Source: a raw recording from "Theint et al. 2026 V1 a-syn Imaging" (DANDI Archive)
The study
Lewy body dementias involve alpha-synuclein aggregates in cortical neurons and impaired visual perception. The authors injected primary visual cortex (V1) of Thy1-jRGECO1a mice with alpha-synuclein pre-formed fibrils, which seed aggregates, or a control solution, and imaged the awake mice through a cranial window over the following months.

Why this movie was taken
It is one of many recordings made to compare spontaneous and visually evoked activity; nobody chose it for what it shows. Mouse 122, awake and head-fixed, faces a black screen 5 months after injection; the file does not say which injection it got. Two-photon imaging of upper layers of V1, depth not stated. jRGECO1a brightens in neurons and their processes when they fire; it does not report aggregates. Left: fluorescence. Right: rise above baseline (dF/F, 0 to +60%, against each pixel's 30th percentile in this clip) in the same field; faint flickering grain is photon noise. Pixels 1.1 µm; 150 frames, 0.4 s apart, each averaging 4 raw frames taken at 10 Hz, so fast events are blurred. The clip is about 1 min from a 3000-frame recording. Frames are rigidly aligned; motion in depth remains, and bleaching is uncorrected.

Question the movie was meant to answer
Without a visual stimulus, which parts of the field change in brightness, when, and how strongly?

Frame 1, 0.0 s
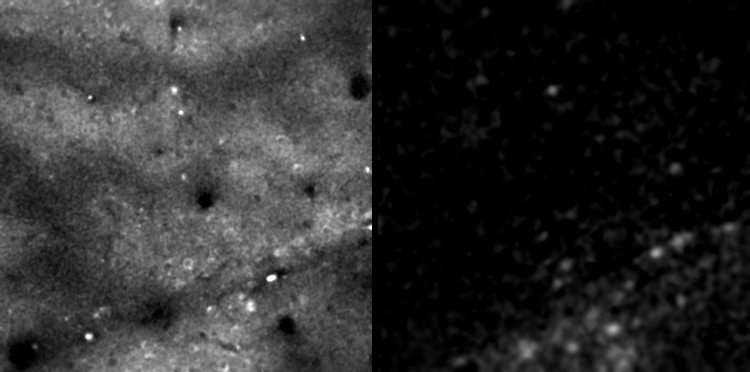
The tissue is the upper cortex of V1, where pyramidal axons and dendrites are woven into a dense neuropil. Neurons expressing jRGECO1a under the Thy1 promoter let calcium in through voltage-gated channels when they spike, so the sensor brightens in somata and processes, then dims as calcium is pumped out. In V1 of anesthetized Thy1-jRGECO1a mice the signal halved in about 110–180 ms after the last response peak (PMC6181368), so a brief burst may fill only one frame here. Most of the grainy glow is probably unresolved neurites. A few small rings near the lower vessel could be somata with sensor-free nuclei, though some look small for that. Round dark holes are probably vessels cut in cross-section, and the broad dim bands are probably shadows of surface vessels. The few intense specks may be sensor trapped in lysosomes, which occurs in these mice (PMC6181368), sensor-filled processes or autofluorescent deposits; they cannot be read as synuclein aggregates.

With a black screen, any firing should come from ongoing cortical and thalamic input and from changes in arousal, and the recording asks where and how strongly it appears.

At this moment most of the field sits near baseline, while the tissue along and beyond the lower oblique vessel is modestly raised, by about 6%, with several brighter spots. This could be neuropil and a few processes active together, but the sharp boundary at a vessel also fits a slight depth shift or vessel movement. Later frames must separate these.

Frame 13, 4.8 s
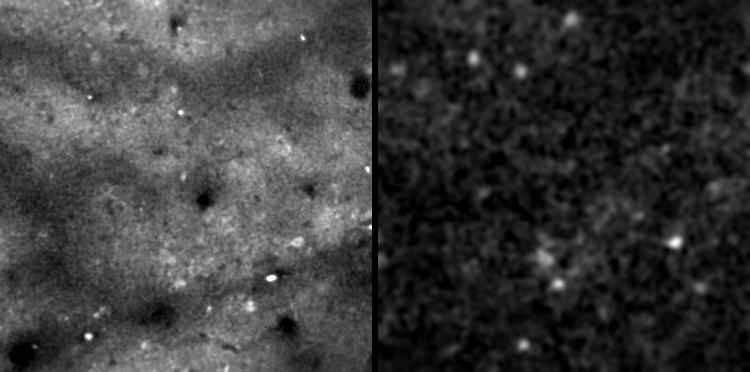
V1 shows sparse, scattered brightening rather than a sustained wave, and some of it is probably tissue moving through the focal plane. The tissue beyond the lower vessel falls back by 0.8 s, is raised again by 4–6% from 1.2 to 2.0 s, drops below baseline at 2.4 s, is raised by 5–7% at 2.8–3.2 s and is gone again by 3.6 s, while tissue above the vessel stays within a few percent of baseline. The speed alone would suit firing, but one-sided switching that ends at the vessel favours movement, though brief shared neuropil activity remains possible.

In between, single spots brighten in different places, as expected if individual neurons or dendrites fire a few spikes at separate times. By 4.8 s neuropil on both sides of the vessel is slightly raised and several compact, soma-sized spots stand out. Two along the vessel, one of them an oval, cell-like body, have been strong since 4.4 s. Arousal-linked input could drive neurons and neuropil together. But a bright speck in the upper field has faded to about half its starting contrast and a small ring above the vessel has faded, so a depth shift probably brought some of these cells into view.

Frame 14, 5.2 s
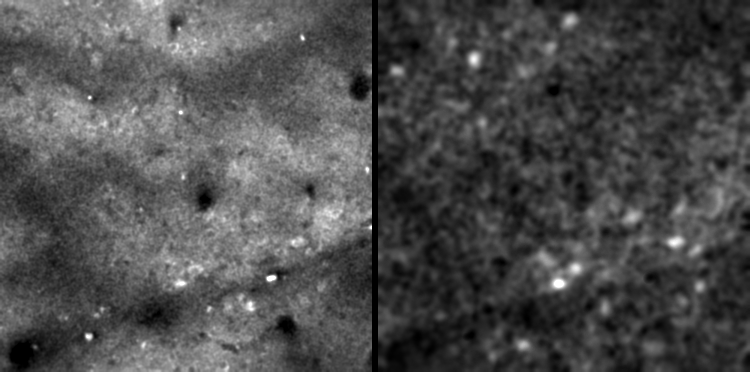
V1's neuropil brightens on both sides of the lower vessel, by about 13–17% above it and 14% beyond it, most strongly toward the vessel's upper end. A rise this broad could be shared synaptic and spiking input, perhaps linked to arousal, reaching many neurites at once. Because both sides rise together, this surge is not the one-sided change seen earlier, and a simple tilt explains it less well. A depth shift probably still contributes.

Fine structure supports that: a small ring-like group in the middle of the field disappears, a cluster of bright points emerges near the top, and the upper-field speck dims again, all within 0.4 s.

Near the vessel, the oval body stays raised, and a compact spot farther along it strengthens while a close neighbour joins it. Calcium lasting through several spikes could sustain these signals, but cells moving into focus could too, so neighbours brightening together cannot yet be read as co-firing.

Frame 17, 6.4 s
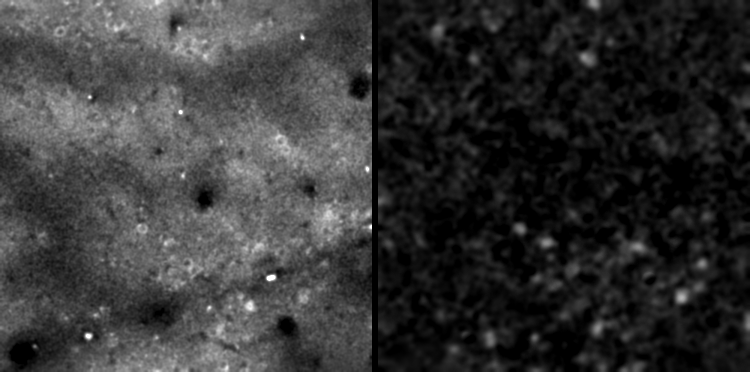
V1's broad neuropil rise peaks at 5.2–5.6 s and falls over 0.8 s, on both sides of the lower vessel alike: about 15% above it at 5.6 s, 12% at 6.0 s and still 4–5% raised at 6.4 s. Waning shared input could produce this, since the sensor clears quickly enough. The oval body and the compact spot farther along the vessel stay bright through 5.6 s and lose about 40–50% of their signal by 6.0 s. That too is no faster than calcium clearance after firing stops.

The structure changes as well, which clearance alone does not explain. Thin rings with dark centres sharpen in the mid-field, including a pair roughly where the earlier ring-like group vanished. These are probably somata whose nuclei exclude the sensor. Most show little dF/F rise, so their appearance is not evidence of firing, and tissue probably moved through the focal plane during the fall.

Two cells in the upper field peak together at 5.6 s, with weaker signals just before and after; brief calcium events or cells passing through focus would fit.

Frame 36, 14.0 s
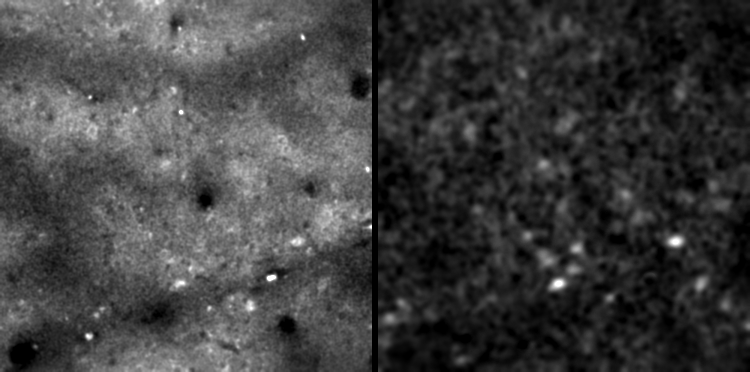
V1 stays sparsely active, with cells brightening one or two at a time, and then at 14.0 s it returns to much the same state as at 4.4–5.2 s. A ring-shaped soma above the lower vessel is raised from 7.6 s, peaks at 8.0 s and has weakened by 8.8 s, when a cell beyond the vessel peaks. Each could be a short spike burst followed by calcium clearance. A cell at the lower edge stays raised from 9.6 to 13.6 s while the surrounding neuropil rises and falls, so repeated firing is plausible there.

The two compact bodies along the lower vessel return together. One is faint at 10.0–10.4 s, neither is evident at 11.6 s, and both are back by 13.2 s and bright at 13.6–14.0 s. Neuropil is raised by about 8% on both sides of the vessel, and several mid-field rings fade. Shared arousal-linked input could recruit both cells. But fine structure elsewhere in the field also resembles 4.4–5.2 s, so tissue returning to the same depth fits at least as well.

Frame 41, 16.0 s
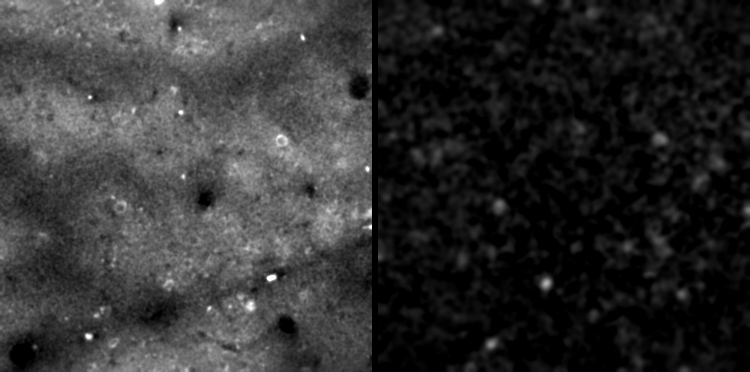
V1 swaps one set of bright cells for another, and the new set includes the better candidate for real firing. The two compact bodies along the lower vessel dim together at 14.4 s and are nearly gone by 14.8 s. Calcium clearance is easily that fast, but mid-field rings sharpen as they fade, again favouring a depth change.

A ring-shaped soma right beside the lost compact body then lights up at 15.2 s, stays strong at 15.6 s and has halved but is still outlined at 16.0 s. That course fits about a second of spiking, with calcium then pumped out. A mid-field ring stays visible throughout with little dF/F rise, so focus alone explains the flash less easily, though local tilt remains possible.

Neuropil rises by about 11% above the vessel at 15.2 s but hardly beyond it; both sides are 7% raised at 15.6 s and near baseline by 16.0 s. This could be a brief shared input or more movement. Another cell near the vessel, weakly raised at 15.2 s, flares at 15.6 s and is gone by 16.0 s. A short burst would look like this with so fast a sensor, but so would a cell crossing focus.

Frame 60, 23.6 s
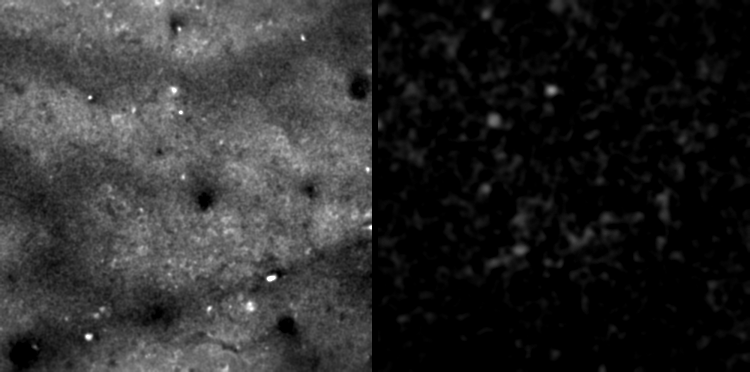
V1 keeps passing activity from cell to cell, but somata still come and go as groups, so focus remains a rival explanation. Two mid-field ring somata strengthen from 16.0 to 17.2 s, when neuropil is raised on both sides of the lower vessel. By 18.4 s the neuropil is near or below baseline and both rings have almost lost their outlines. Shared input could raise them together, but the lost outlines favour a depth shift.

A cell at the lower edge, already raised at 16.0 s, brightens again from 19.2 s, peaks at 20.0 s while most tissue is only slightly raised and is gone by 20.8 s. A spike burst fits best.

Activity then widens: a ring soma in the upper left flares at 20.4 s as neuropil rises by 7% on both sides, and several mid-field somata peak at 20.8 s. The strongest of these declines over about a second, returns more weakly at 22.0–22.4 s as a close neighbour joins it, and both are dim by 23.6 s, when rings blur widely. The upper-left soma brightens again at 22.4 s and has also dimmed by then. By contrast, the compact upper-field speck strengthens steadily to 23.6 s. It has faded and returned gradually before, so a depth change is more likely than calcium.

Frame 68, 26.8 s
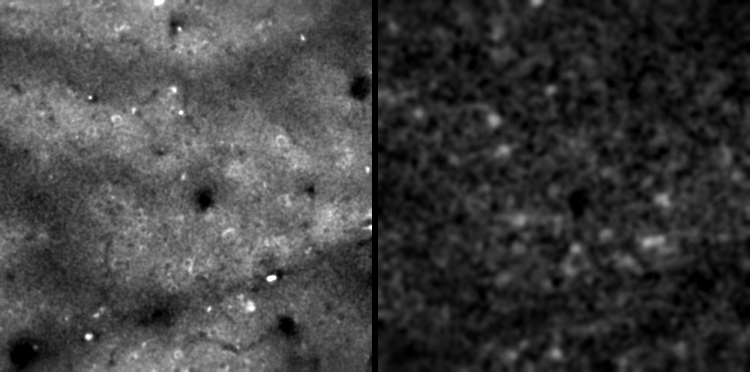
V1 keeps firing sparsely, with brief single-cell signals, and then much of the neuropil brightens, first beyond the lower vessel and then on both sides. A lower-edge cell rises at 24.0 s, peaks at 24.4 s and is faint at 24.8 s, as expected if calcium from a few spikes is being cleared; a different lower-edge cell flares at 26.4 s and halves by 26.8 s.

A ring-shaped soma above the lower vessel is faintly outlined at 24.0–24.4 s, almost lost at 24.8 and 25.2 s, bright at 25.6 and 26.0 s and mostly gone by 26.4 s. A short burst fits, but the lost outline means refocusing could have amplified it. As it brightens, tissue beyond the vessel rises by about 10%, twice as much as above it, so the tissue may have tilted at that moment.

By 26.8 s dF/F is raised by 8–9% on both sides of the vessel, while ring somata sharpen in the upper and mid-field and an elongated signal appears above the vessel. Arousal-linked input could recruit neurites this widely. However, the simultaneous sharpening favours motion, so these cells cannot be read as co-firing.

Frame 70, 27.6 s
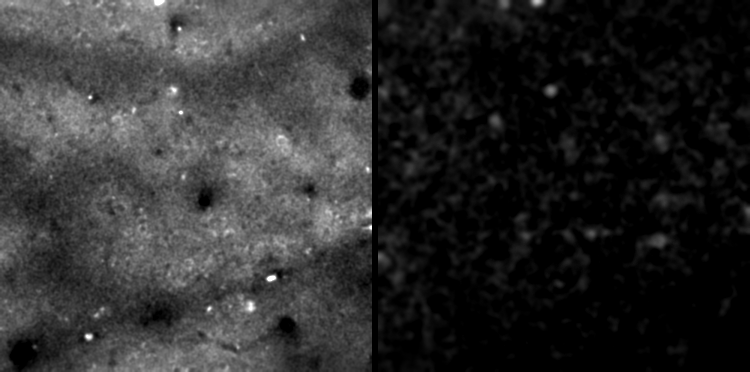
V1's widespread brightening collapses within 0.8 s, briefly leaving a few somata above the quieter neuropil. The tissue beyond the lower vessel falls first, from 8% above baseline to 3% below it at 27.2 s, and most of the field above the vessel follows by 27.6 s. Waning shared input could end this quickly, because the sensor clears fast. But the drop below baseline on one side and the blurring of several rings by 27.6 s favour movement through focus.

The best candidate for firing is a mid-field ring soma. Already outlined at 26.8 s with little dF/F rise, it flares at 27.2 s as the neuropil falls, then dims while still outlined. A few spikes followed by calcium clearance would fit, though its softer outline at 27.6 s suggests focus shaped the drop too.

Two cells between it and the lower vessel, already raised at 26.8 s, stay bright at 27.2 s and fade together. The lower one's signal is elongated at first and more compact at 27.2 s, from motion or from a neighbour fading. The upper-field speck stays bright at 27.6 s, more likely because this depth suits it than from lingering calcium.

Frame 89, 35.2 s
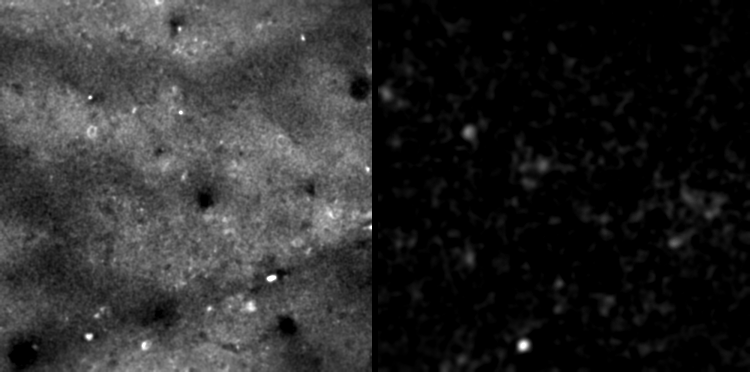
V1 moves through sparse firing to a stronger, more shared brightening at 32.4–32.8 s, then back to isolated cells. Two somata along the upper side of the lower vessel brighten at 28.8 s and have mostly faded by 30.0 s. The same two return at 32.4 s at the top of the dF/F scale, with a cell beyond the vessel, as neuropil rises by 11% beyond the vessel and 7% above it. By 32.8 s the neuropil is already subsiding beyond the vessel, while a ring soma beside one of the two becomes equally bright. Shared, perhaps arousal-linked, input could recruit them together. But these are the two cells seen at 5.2 and 14.0 s, and fine structure around them resembles 5.2 s again, so a return to the same depth fits well.

At 34.0 s all three are dim and another mid-field soma, already raised at 33.6 s, is bright; it has more than halved by 34.4 s, as a short burst would. Neuropil is slightly raised above the vessel but 4% below baseline beyond it, again suggesting tilt or movement.

At 35.2 s the neuropil is quiet and a compact lower-edge cell, rising since 34.8 s, flares strongly, the best candidate here for a spike burst. A left-side ring soma, also outlined faintly at 28.8 and 32.8 s, reappears more modestly, from calcium or focus.

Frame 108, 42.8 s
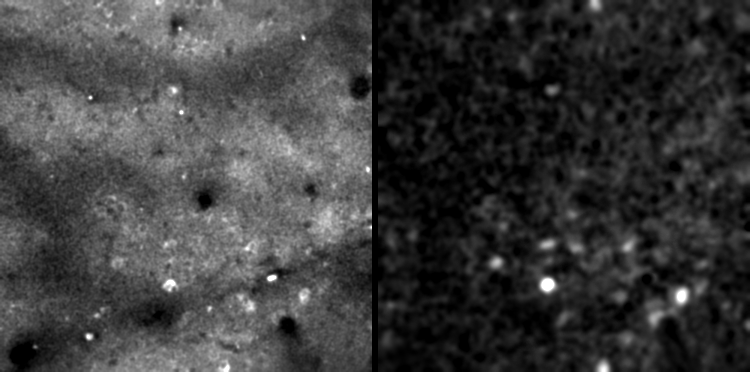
V1 keeps firing sparsely, with different cells standing out in turn, until a stronger cluster brightens at 42.8 s. The lower-edge cell noted at 35.2 s fades gradually to 36.4 s, flares again at 37.6–38.0 s and a third time from 40.4 to 41.6 s, peaking at 40.8 s, with little or no signal between. Its shape stays the same, and its flares follow neither the neuropil nor any evident return of fine structure elsewhere. Repeated spike bursts explain this series best, though a local depth change cannot be excluded.

At 38.0 s the two somata along the upper side of the lower vessel brighten together once more, and another mid-field soma flares at 38.4 s, when neuropil is only slightly raised. The pair's repeated joint appearance still fits a revisited depth.

Neuropil is raised by about 6% at 41.6 s and slightly more at 42.8 s, when a ring-like soma just above the lower vessel and a cell beyond it reach the top of the dF/F scale. Both were weak at 42.0 s and clearly rising at 42.4 s, so neither switched on abruptly. Several weaker cells join them, mostly above the vessel. Arousal-linked input could recruit such a group, but a different set of cells has come into view, so refocusing may contribute.

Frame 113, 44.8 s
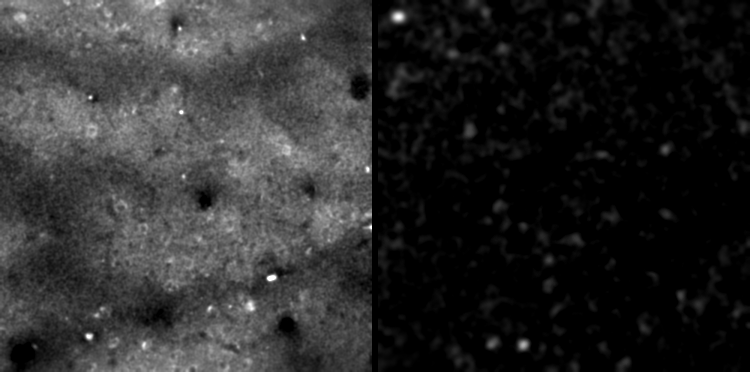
V1's active cluster passes its brightness to neighbouring cells as its neuropil surges, and the tissue then falls quiet. The ring-like soma above the lower vessel and the cell beyond it stay near the top of the dF/F scale at 43.2 s, as weaker cells join them along the vessel. At 43.6 s that soma has dimmed to about half but is still outlined, and the compact soma right beside it, one of the pair seen together several times before, becomes the bright one. Neuropil peaks at the same moment, 13% up above the vessel and 11% beyond it. The first soma's fall fits calcium clearance after about a second of spiking. The switch to its neighbour could be new firing, but fine structure elsewhere again resembles 5.2 s, so a depth change probably helped.

Neuropil fades from 44.0 s and is at or below baseline almost everywhere by 44.8 s. Shared input may have ended, but such a widespread drop also fits movement.

Against this quiet tissue, a soma in the upper corner brightens strongly at 44.8 s, and a second lower-edge cell joins one already raised at 44.4 s. Sparse firing is plausible, though an upper-field ring that sharpens with little dF/F rise shows that focus is still changing.

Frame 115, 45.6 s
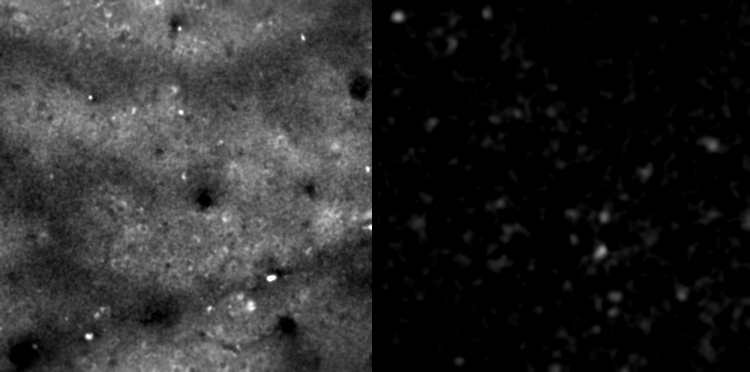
V1 stays quiet overall, with most neuropil near or below baseline, while a few weakly raised cells replace those seen at 44.8 s. The upper-corner soma dims in steps through 45.2 s and is still raised at 45.6 s. That is slower than calcium clearance after one short burst, so a strong burst or a few further spikes would fit, although the cell's outline also softens.

The lower-edge pair dims faster. The brighter cell, the one that flared three times between 34.8 and 41.6 s, halves by 45.2 s and then fades, and its weaker partner is lost at once. Calcium clearance is fast enough to do this. The sharp upper-field ring, still faint at 45.2 s, is lost by 45.6 s, so focus is changing too and these endings cannot separate the two causes.

By 45.6 s a compact spot just above the lower vessel is the strongest newcomer, with fainter neighbours beyond the vessel. A few spikes could produce these modest rises, but with focus changing, they may only have come into view.

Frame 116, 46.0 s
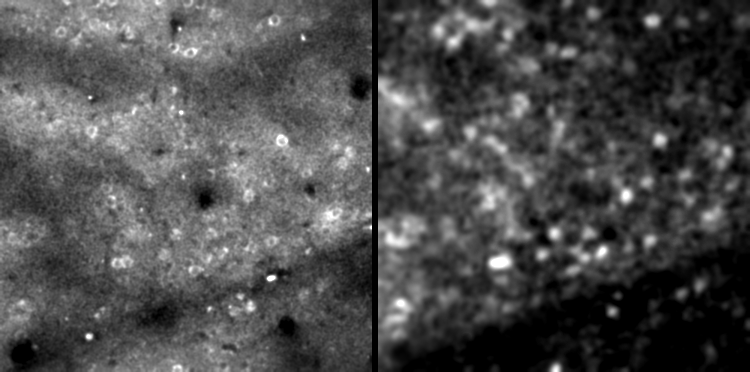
V1 tissue has probably shifted abruptly to another depth or tilt, bringing a different set of neurons into view and making much of the cortex look active at once. Within 0.4 s, neuropil rises broadly above the lower vessel, most strongly toward the left side, while tissue beyond the vessel stays mostly at or below baseline. Arousal-linked input could excite neurites this widely, but many ring somata sharpen simultaneously in the upper and mid-field, and the vessel again marks the boundary.

The strongest signal comes from two touching ring somata on the left, above the vessel. Both could have fired together, but their outlines were barely evident at 45.6 s, so focus could create much of the rise. A large mid-field ring likewise appears with only a modest dF/F increase.

The compact spot just above the vessel persists and strengthens through the shift, so continued firing is possible there, though improved focus could also brighten it.

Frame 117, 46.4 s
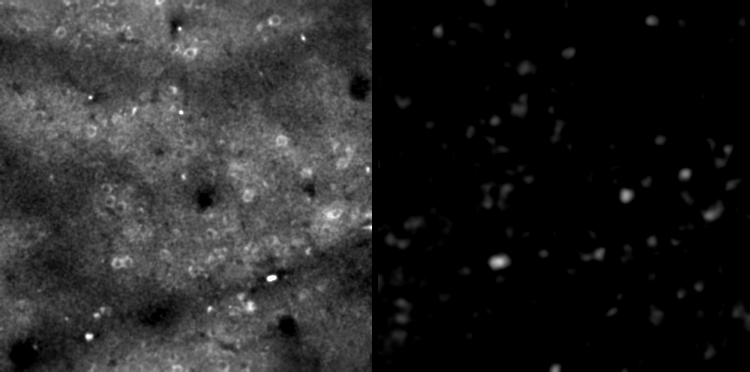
V1's broad neuropil brightening is over within 0.4 s, and the tissue now falls on both sides of the lower vessel to its dimmest level so far, about 8% below baseline above it and 6% beyond it, leaving only a scatter of somata raised. Shared input could have ended, and calcium clearance could return the neuropil to baseline this quickly, but it should not carry the tissue so far below its usual level. Movement therefore probably shaped both frames. Many ring somata keep their outlines and a mid-field group looks sharper, which suggests a small shift or tilt rather than a full return to the 45.6 s depth.

The two touching somata on the left remain the strongest pair. Their signal nearly halves but they stay clearly outlined, so calcium lingering after a few spikes is plausible, though simply staying in focus would also keep them above baseline.

A mid-field soma toward the right also stays raised while its ring becomes clearer, and the large ring above it dims. The compact spot just above the vessel falls to a faint trace, as it would if its calcium cleared or it left focus.

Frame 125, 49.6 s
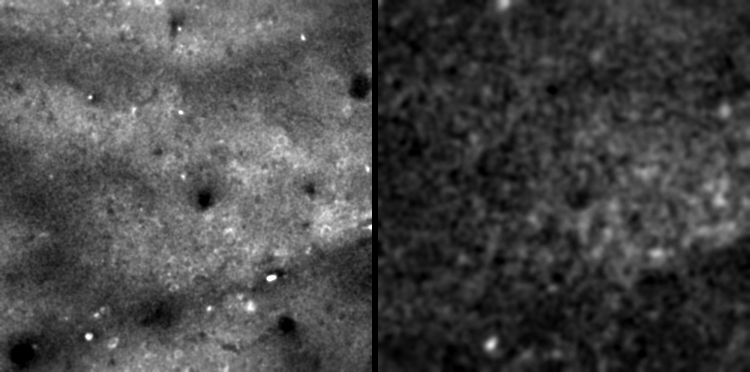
V1's neuropil brightens over about 0.8 s, after a quiet spell with only a few cells raised. The touching pair on the left loses its strong dF/F signal by 46.8 s and its outlines fade, which fits both cleared calcium and lost focus. By 47.6 s most rings have blurred, indicating another depth shift.

An upper-corner soma and a mid-field soma are bright at 47.6 and 48.0 s and faint at 48.4 s, as brief spiking followed by calcium clearance would predict. The corner soma is the one that lit at 44.8 s, so it has now probably fired twice. Two close neighbours differ in timing: one fades by 48.0 s as the other appears.

The two sides of the lower vessel alternate at first: at 48.8 s tissue above it dips below baseline while tissue beyond is 5% raised, and at 49.2 s the reverse holds. Then both rise, to 12% above and 8% beyond at 49.6 s, most strongly near the vessel's upper end. The alternation suggests tilt, so the shared, perhaps arousal-linked, input that a rise without widespread ring sharpening would suggest is only one possibility. A lower-edge ring soma, bright at 49.2 and 49.6 s, may be firing or newly in focus.

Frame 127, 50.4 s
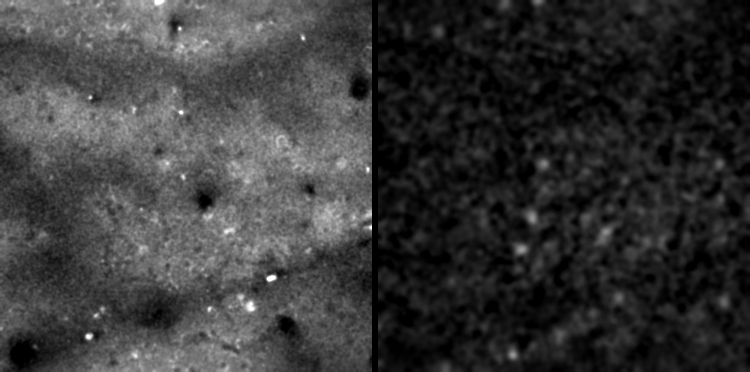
V1's broad neuropil brightening subsides gradually: tissue above the lower vessel is 9% raised at 50.0 s and still 6% raised at 50.4 s, while tissue beyond it peaks slightly later, at 10% at 50.0 s, before falling to 6%. A waning shared input followed by calcium clearance fits this graded fall on both sides. The later peak beyond the vessel could be spreading activity, but tilt would also delay one side, and ring somata near the vessel's upper end blur, so focus is changing too.

The lower-edge ring soma loses its strong signal by 50.0 s, within the time calcium needs to clear, and its outline by 50.4 s, so focus may have helped. A different lower-edge cell is raised at 50.0 s and remains so at 50.4 s.

Three compact mid-field cells hold a modest signal, near 30%, from 50.0 to 50.4 s and stand out as the surrounding neuropil falls; a fourth, above the vessel, joins them at 50.4 s. A few continuing spikes in each would keep them raised while neuropil declines, though a focal plane that suits them would do the same.

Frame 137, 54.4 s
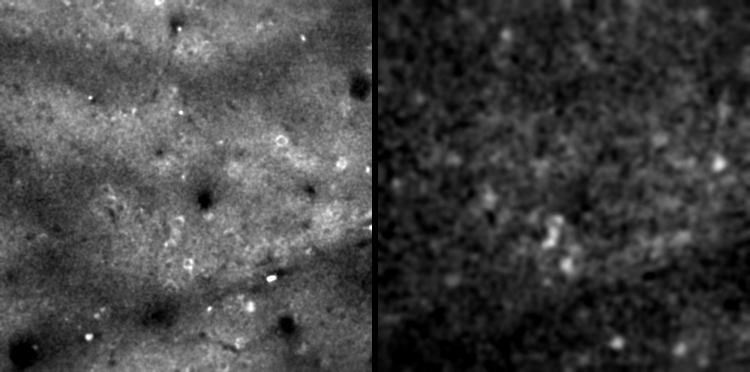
V1 stays sparsely active while its neuropil swings up and down, and one ring soma just above the lower vessel behaves more like a firing neuron than its neighbours. A small, stretched body beside it is raised at 52.4 s. The ring itself appears at 53.2 s and is raised by about 20% at 53.2 and 53.6 s, when neuropil drops to or below baseline, then climbs to about 40% by 54.4 s, when it surges. Repeated spikes could build calcium this way, though its ring also stays in focus, which could sustain part of the signal. It stands where a ring lit at 25.6 s, so it is probably the same cell.

A lower-edge cell flares at 52.8 s, when tissue beyond the vessel is 9% raised, and another soma above the vessel reaches the top of the scale at 54.0 s. By 54.4 s neuropil is 11% up on both sides of the vessel, two touching somata next to the ring are also bright, and a cell near the far edge flares. Arousal-linked input could recruit them with the neuropil. But the large mid-field ring and several others sharpen together, so another depth shift probably contributes.

Near the vessel, the two somata of the recurring pair brighten again at 52.0 s.

